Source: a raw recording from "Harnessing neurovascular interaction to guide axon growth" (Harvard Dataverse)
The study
The authors grow microvessels from human brain endothelial cells (hCMEC/D3, unlabelled) and GFP-labelled human brain pericytes in a collagen/hyaluronan hydrogel inside a microfluidic device, with or without interstitial flow, and test their barrier function. No neurons are described in this assay.

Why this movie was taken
It is one of many stage positions recorded for a barrier assay. 4-kDa FITC-dextran is perfused through the gel, outside the vessels; other recordings add thrombin to disrupt the barrier. This gel is labelled static (read as grown without flow), with no thrombin named; day 5 per the paper. One confocal plane, one 488 nm channel in grey: GFP (bright cells) and dextran (diffuse) share it, and anything excluding dye looks dark. 0.82 µm/pixel, field about 630 µm wide. 72 frames, 60 s apart: frames 1-60 are 0-59.0 min, frames 61-72 are 65.3-76.4 min (two files joined across a pause). Perfusion onset and pump rate are unrecorded. Images are smoothed and shrunk, with fixed contrast and gamma 0.7, and are not registered, so gel or focus drift can shift cells or take them out of plane. Fields were not chosen for content and need not contain a lumen.

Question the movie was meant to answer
How does dextran fluorescence change over time in the gel and inside any vessel lumen in this field?

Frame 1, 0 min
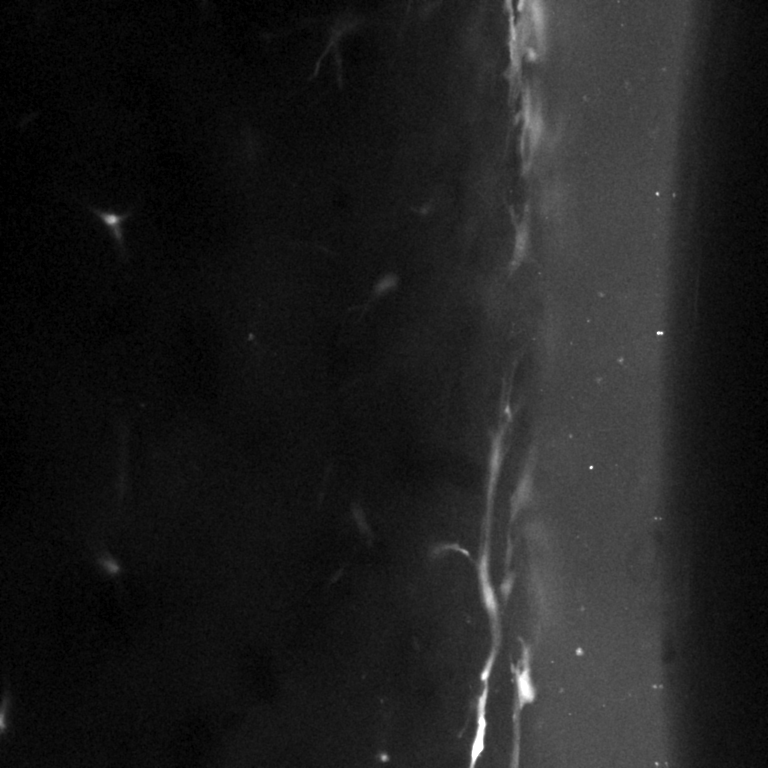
This is an engineered piece of brain microvasculature: hCMEC/D3 endothelial cells that can assemble into tubes, and GFP-labelled pericytes that can wrap and support them, in a collagen/hyaluronan gel. In brain capillaries, endothelial tight junctions, reinforced by pericyte signals, restrict paracellular leak. A 4-kDa dextran is small enough to diffuse readily through the hydrated matrix, so an intact vessel should delay its entry from the gel and stay darker inside, while a leaky one should fill.

At this first time point the dextran is mostly still outside the gel. It fills a uniform strip about 110 µm wide, probably a fluid channel or gap beside the gel. The strip ends at a smooth, slightly curved border, and the dye-free zone beyond could be device wall or trapped air. Only a faint haze reaches into the matrix next to the strip, and the deeper gel is nearly dark, so diffusion has probably just begun.

Pericytes have stretched into long, thin processes along the gel's edge, as cells often do when they spread along a boundary; unlabelled endothelium could lie there too, but cannot be seen. Deeper in the gel, scattered pericytes are stellate or spindle-shaped, many out of focus. No lumen can be identified, because without dye around it a dark vessel would look like dark gel.

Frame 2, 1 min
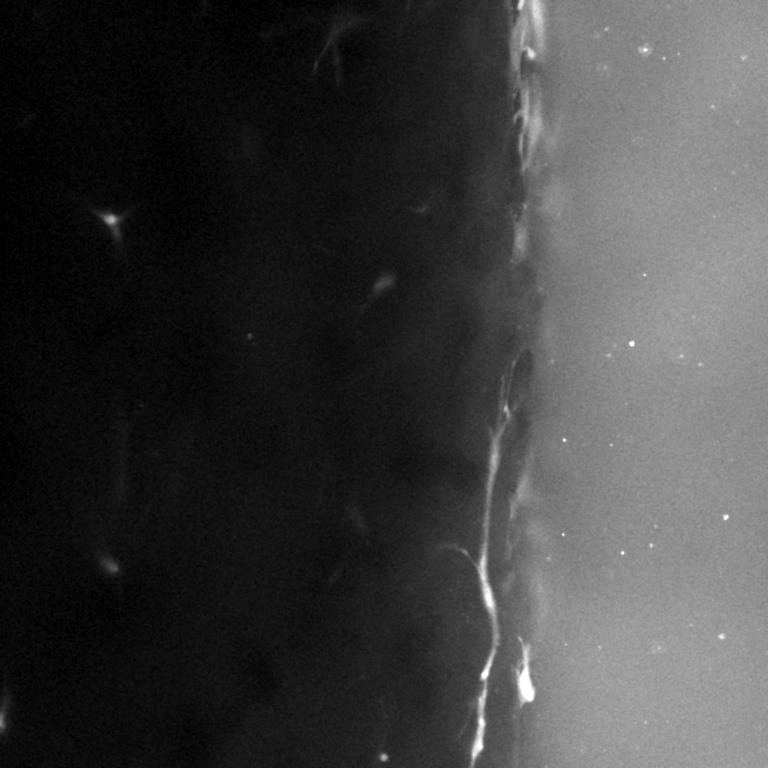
A more concentrated dextran supply has reached the fluid beside the gel: within one minute the fluid roughly doubles in displayed brightness and fills the formerly dye-free zone out to the field's edge. That zone was therefore not a fixed wall. A displaced air bubble or an advancing liquid front is the likeliest explanation, since the deep cells stay in place and a small focus change could not remove so wide a dark region. The small particles have changed position, which fits moving fluid.

The matrix has barely brightened, so dye concentration now drops steeply at the gel's edge. A 4-kDa dextran diffuses in water at about 150 µm²/s (PMC3821608), so through open hydrated gel it would be expected to spread roughly 100-200 µm in a minute. Either the dye arrived only moments ago, or something at the edge slows its entry.

Edge pericytes keep their elongated shapes, though some processes fade, probably through focus. Between them and the fluid a narrow dye-poor band stands out, which could be gel or unlabelled endothelium; nothing yet shows it is a lumen.

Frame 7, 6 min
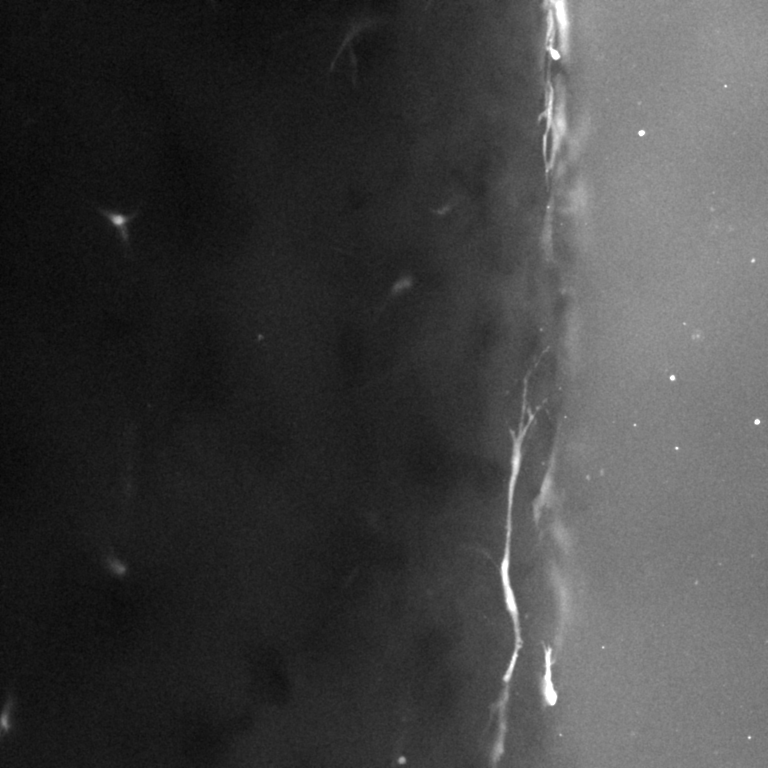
Dextran is now seeping into the matrix. Haze has risen gradually through the gel, strongest within about 100-200 µm of the edge, while the far side remains nearly dark. A steep drop still persists at the boundary. After five minutes, free 4-kDa diffusion should have smoothed it considerably, so simple late arrival explains it less well. Resistance at the edge, perhaps from a cell layer or compacted matrix, is more likely, although dye partitioning, opposing fluid movement or light from fluid above or below a sloping gel edge could contribute. The supply fluid has dimmed slightly, so a rising source does not explain the matrix brightening.

The gel is also deforming: edge pericytes have been carried about 20 µm toward the fluid, roughly 6 µm of it in the first minute and about 3-4 µm/min since, but the deepest cells have moved only about 3-6 µm. This graded displacement suggests stretching of roughly 4%, probably from swelling or relaxation after a pressure change, not pericyte migration or stage drift alone. The long pericyte sharpens while its side branch fades in place, so the gel is probably also shifting slightly through focus.

Rising dye reveals soft dark patches in the matrix, possibly unlabelled cells or vessels, but none has a clear lumen wall.

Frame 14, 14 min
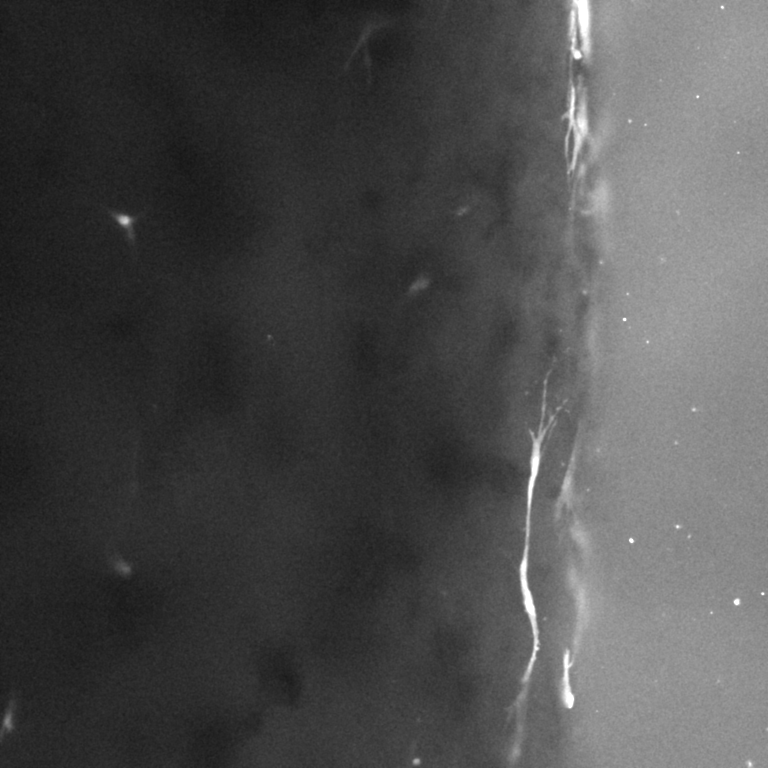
Dextran has now spread through the whole visible matrix, including the far side that was almost dark at 6 min. That reach fits expected 4-kDa diffusion over this time, but the supply fluid has also brightened, so part of the rise probably reflects a stronger source. The gel is still clearly darker than the fluid, which continues to favour resistance or unequal partitioning at the edge, without showing that endothelium causes it.

The soft dark patches keep most of their contrast as the surrounding gel brightens, and they travel with it. They are therefore probably embedded, dye-poor structures, such as unlabelled endothelial cells or out-of-focus vessels. None shows a wall or tubular outline, so barrier function cannot be judged here.

The gel keeps stretching: edge pericytes moved about 15-18 µm, mid-gel cells 9-14 µm and the farthest about 2-5 µm. The edge speed has fallen from nearly 4 to about 2.5 µm/min, consistent with swelling or pressure relaxation. Pericyte bodies and main processes keep their shapes, so the cells are being carried rather than contracting or crawling; the long pericyte's side branch is lost from view, probably through focus.

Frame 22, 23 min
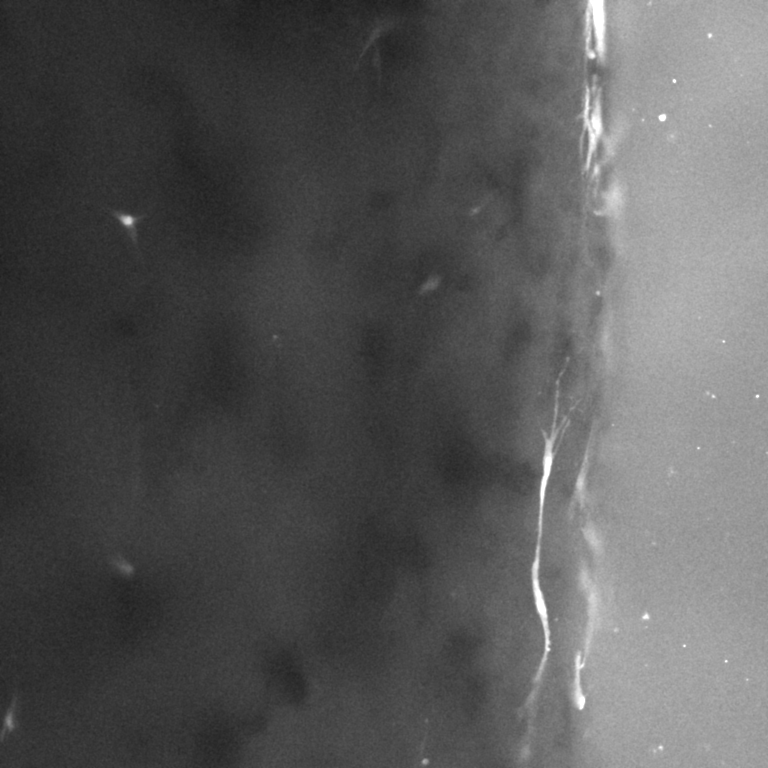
Dextran continues to load the matrix, only a little more slowly than before. The gel beyond the edge brightens by about half, while the supply fluid gains only about a sixth, so most of the rise is dye entering the matrix rather than a stronger source. The drop at the gel's edge persists about 20 min after the dye arrived, which weakens late arrival further. Edge resistance, lower dye partitioning or light from fluid over a sloping gel edge could each maintain it. Plain collagen slows probes of this size only slightly (PMC3842966), so diffusion through the collagen alone is a poor explanation.

The dye-poor structures, including a branched one below the upper edge pericytes and a band reaching the long pericyte, brighten in step with their surroundings and keep their contrast. Unlabelled cells excluding dextran would behave this way, with out-of-focus dye adding light over them, but so could sealed vessels lying out of focus, and no lumen wall is visible.

Gel stretching is slowing further. Edge pericytes travel about 9-12 µm, mid-gel cells about 9 µm and the deepest 1-2 µm, so the edge moves at roughly 1.2-1.5 µm/min. This fits relaxation towards equilibrium, with the pericytes carried along. The lowest part of the long pericyte fades in place, probably through focus.

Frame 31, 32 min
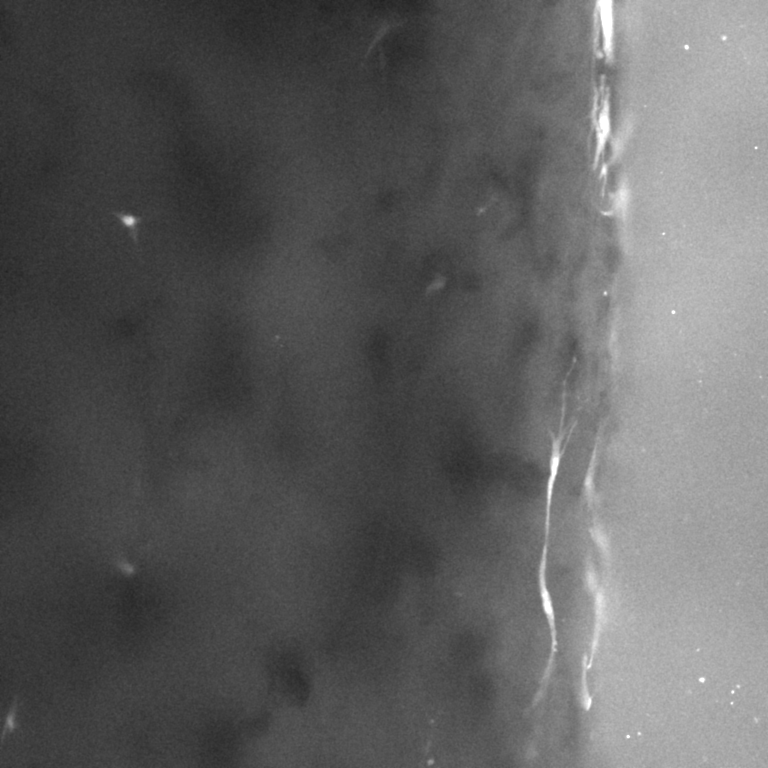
Dextran is still loading the matrix, though the rate is falling. The gel beyond the edge brightens by about a quarter over this interval, including its far side, and the supply fluid gains less than a tenth, so the gel is slowly catching up yet stays much darker. The change at the edge remains abrupt, and behind it dye falls away over roughly the first 100 µm of gel. Lower partitioning could produce a lasting step, but while loading continues it cannot be told from slow entry through cells or compacted matrix.

The dye-poor patches keep their contrast. The branched one below the upper edge pericytes has arms like those of a spread, unlabelled cell, probably endothelial, and stands out from the gel as strongly as before. No lumen is identifiable, so dye exclusion here does not measure barrier function.

Gel stretching slows again: edge pericytes move about 6-7 µm, mid-gel cells about 4-5 µm and the deepest about 1 µm. Edge speed falls to roughly 0.7 µm/min, as expected if a hydrated network is redistributing fluid towards equilibrium. The long pericyte keeps its course while being carried, but its GFP signal drops by about a quarter as that of the upper edge pericytes holds, so it is probably leaving the focal plane.

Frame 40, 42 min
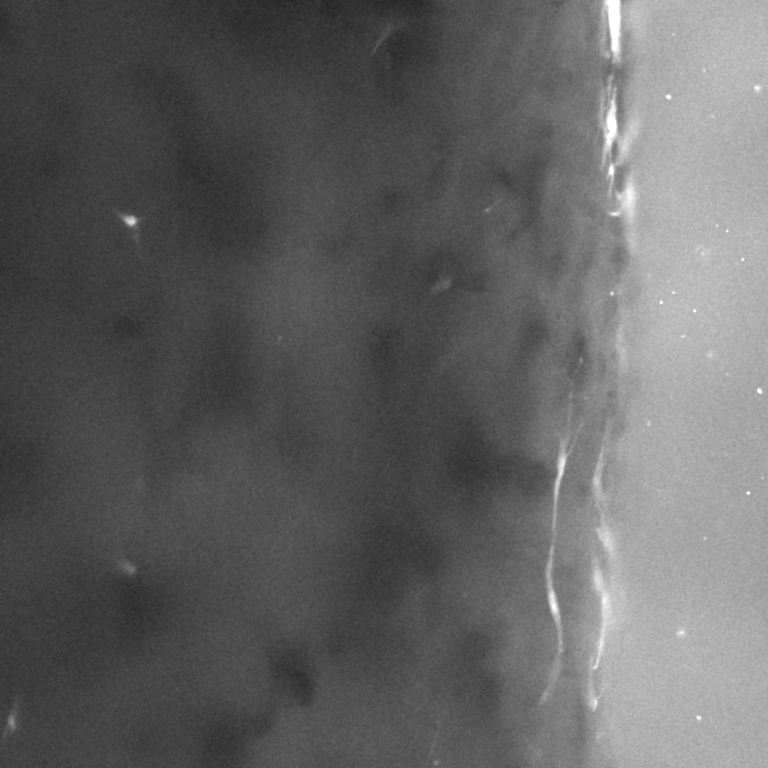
Dextran loading is slowing but has not stopped: the gel beyond the edge gains a further tenth or so, while the supply fluid gains only a few percent. The gel remains about a quarter as bright as the fluid. Its dye profile is steep across the first 100 µm or so behind the edge and nearly flat, though patchy, beyond that. Partitioning alone would give a sharp step, so the near-edge slope needs something more, such as unfinished loading, fluid light over a sloping gel edge or uneven matrix density.

The gel is still stretching, and still slowing a little. Edge pericytes move about 5-6 µm, mid-gel cells 3-5 µm and the deepest about 1 µm, so the edge advances at roughly 0.6-0.7 µm/min. A slow decay of this kind would fit fluid redistribution or creep in a collagen network.

The long pericyte dims by about a third while keeping its shape. A lower edge pericyte and several dye-poor patches near the edge sharpen meanwhile, so the gel is probably shifting through focus rather than the cell losing GFP. The branched patch keeps its contrast, but no lumen appears, so barrier function remains untested here.

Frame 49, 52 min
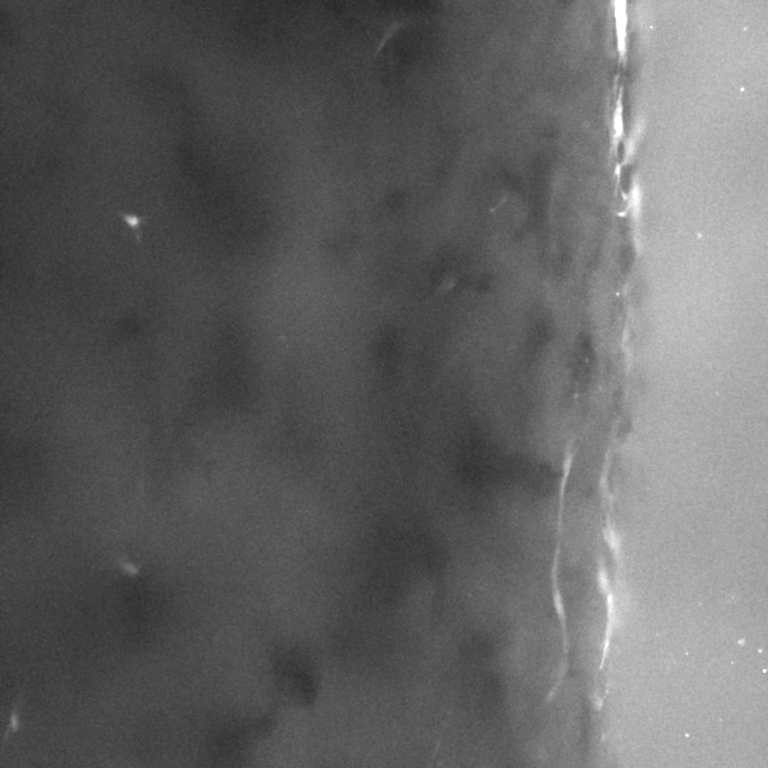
The gel is still stretching, more slowly each interval. Edge pericytes are carried another 4-5 µm toward the fluid, mid-gel cells about 3-5 µm and the deepest 1-2 µm, so the edge moves at roughly 0.5-0.6 µm/min. This steady decline fits a collagen/hyaluronan network approaching equilibrium after swelling or a pressure change, although a weak sustained load could prolong the tail.

The long pericyte dims by a further third and its fine upper branches fade, but its course and spacing from the edge pericytes hold. Upper edge pericytes stay bright and a lower one brightens, so tilt or shift through focus explains this better than retraction or general bleaching.

Dextran is close to its plateau: the gel beyond the edge gains less than a tenth and the supply fluid hardly changes. The edge drop and the near-edge slope persist. The dye-poor patches, including the branched one, keep their contrast, and no lumen appears, so barrier function remains untested here.

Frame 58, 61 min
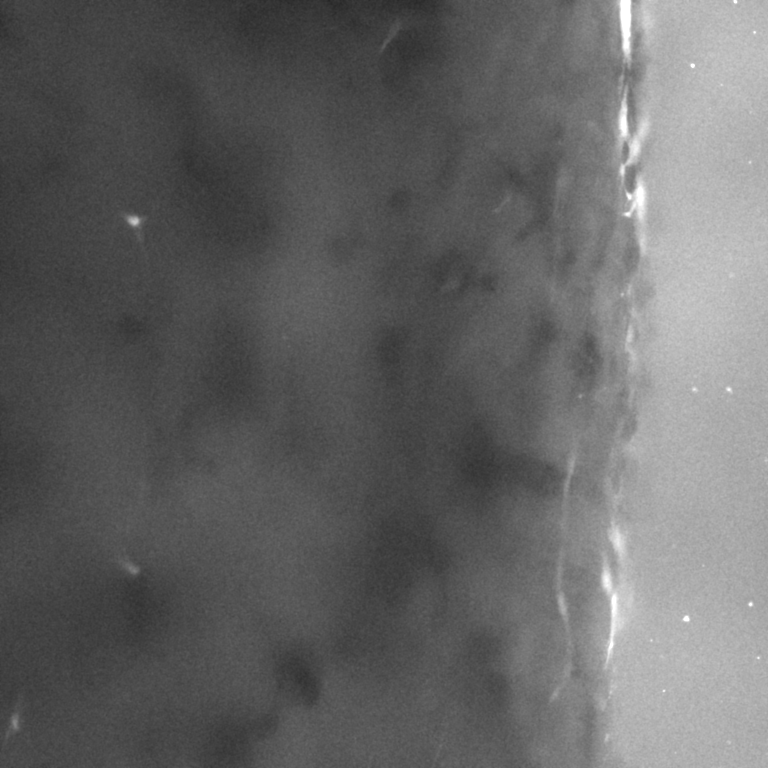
Dextran is nearing its plateau while the gel's stretching continues to fade. The deep matrix gains only about 4% and the supply fluid about 2%, with the edge drop and near-edge slope intact. The upper edge pericytes travel about 4 µm, mid-gel cells about 3 µm and the deepest 1 µm or so, so the edge moves at roughly 0.5 µm/min, slightly slower than before. The network is still yielding in a graded way, with the cells carried passively.

The long pericyte dims further while a lower edge pericyte brightens and the upper ones hold, so slow tilt through focus remains likelier than bleaching. The branched dye-poor patch keeps nearly all its contrast, so dye is not visibly filling it.

Small dye-excluding bodies sit between and just below the upper edge pericytes, one bulging slightly into the fluid. They may be unlabelled endothelial cells on the boundary, but they look patchy and do not demonstrate a sealing layer. No lumen appears.

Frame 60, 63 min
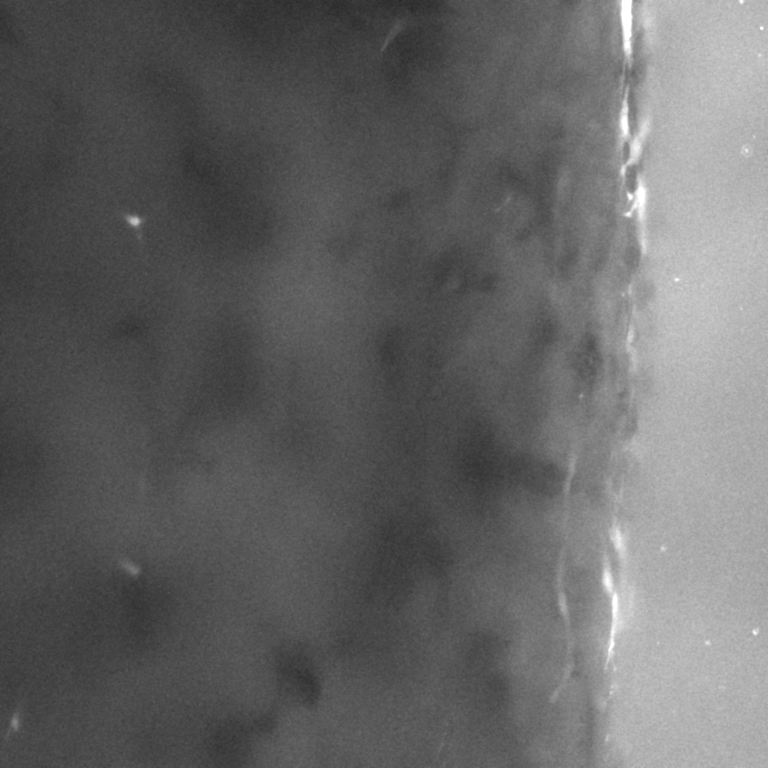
The gel and its dye are essentially unchanged over these two minutes. The supply fluid and matrix hold steady, with the edge drop and near-edge slope intact. Edge pericytes shift by no more than about 1 µm, close to what can be resolved and compatible with the previous creep of roughly 0.5 µm/min, so the collagen/hyaluronan network may still be relaxing slowly.

The deep pericyte keeps its body and faint tail, and the dye-poor patches, including the branched one, keep their contrast. The dye-excluding bodies among the edge pericytes persist, probably as unlabelled cells. With no identifiable lumen, barrier function remains untested here.

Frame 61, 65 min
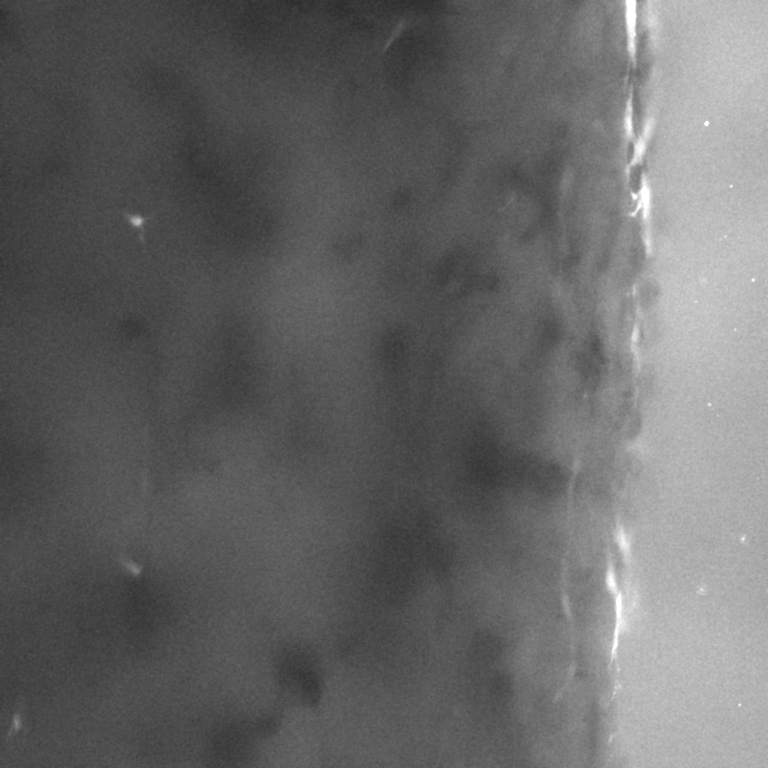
The gel's collagen/hyaluronan network has probably kept stretching toward the fluid through the recording pause of about 6 min. The edge pericytes shift together by about 3 µm, mid-gel structures about 2-3 µm and the deepest cells 1-2 µm. The deep cells move more than slow creep would predict, so 1-2 µm is probably shared displacement of the sample. Relative to them the edge advances only about 1.5 µm, or roughly 0.2 µm/min, so the stretch is still slowing.

Dextran gains a few more percent in the deep matrix across the gap, with the edge drop and near-edge slope intact. The dye-excluding bodies among the edge pericytes remain dark, including the one bulging into the fluid, consistent with intact unlabelled cells. The long pericyte dims slightly further along an unchanged course, again probably through focus. No lumen is identifiable, so endothelial barrier function remains untested.

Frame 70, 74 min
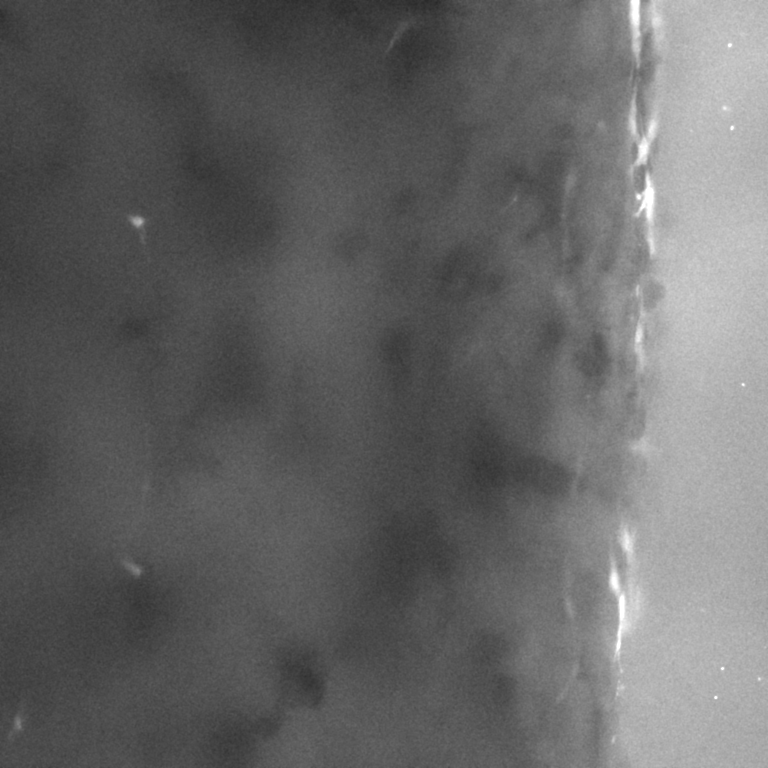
The gel's stretching is almost spent. Over about nine minutes the edge pericytes travel roughly 3 µm, mid-gel structures about 2 µm and the deepest cells 1 µm or less. Part of this comes as one small shift of the whole sample; otherwise the edge moves at only about 0.2 µm/min, as expected if the collagen/hyaluronan network is relaxing under a weak remaining load.

Dextran is now at its plateau: neither the deep matrix nor the supply fluid gains, and the edge drop and near-edge slope remain. The matrix is therefore no longer simply catching up with the supply, so unequal partitioning, dye loss into gel beyond the field or optical overlap at a sloping edge becomes likelier. The dye-excluding body bulging into the fluid now has a clearer rounded outline and remains dark, as an intact unlabelled cell would, though its identity is unproven. The band reaching the long pericyte also stays dark.

The long pericyte now shows only faint segments along its old course, while a lower edge pericyte brightens and a thin process beside the branched patch becomes clearer. Opposite changes in different cells favour tilt through focus over bleaching or retraction. No lumen is identifiable, so barrier function remains untested here.

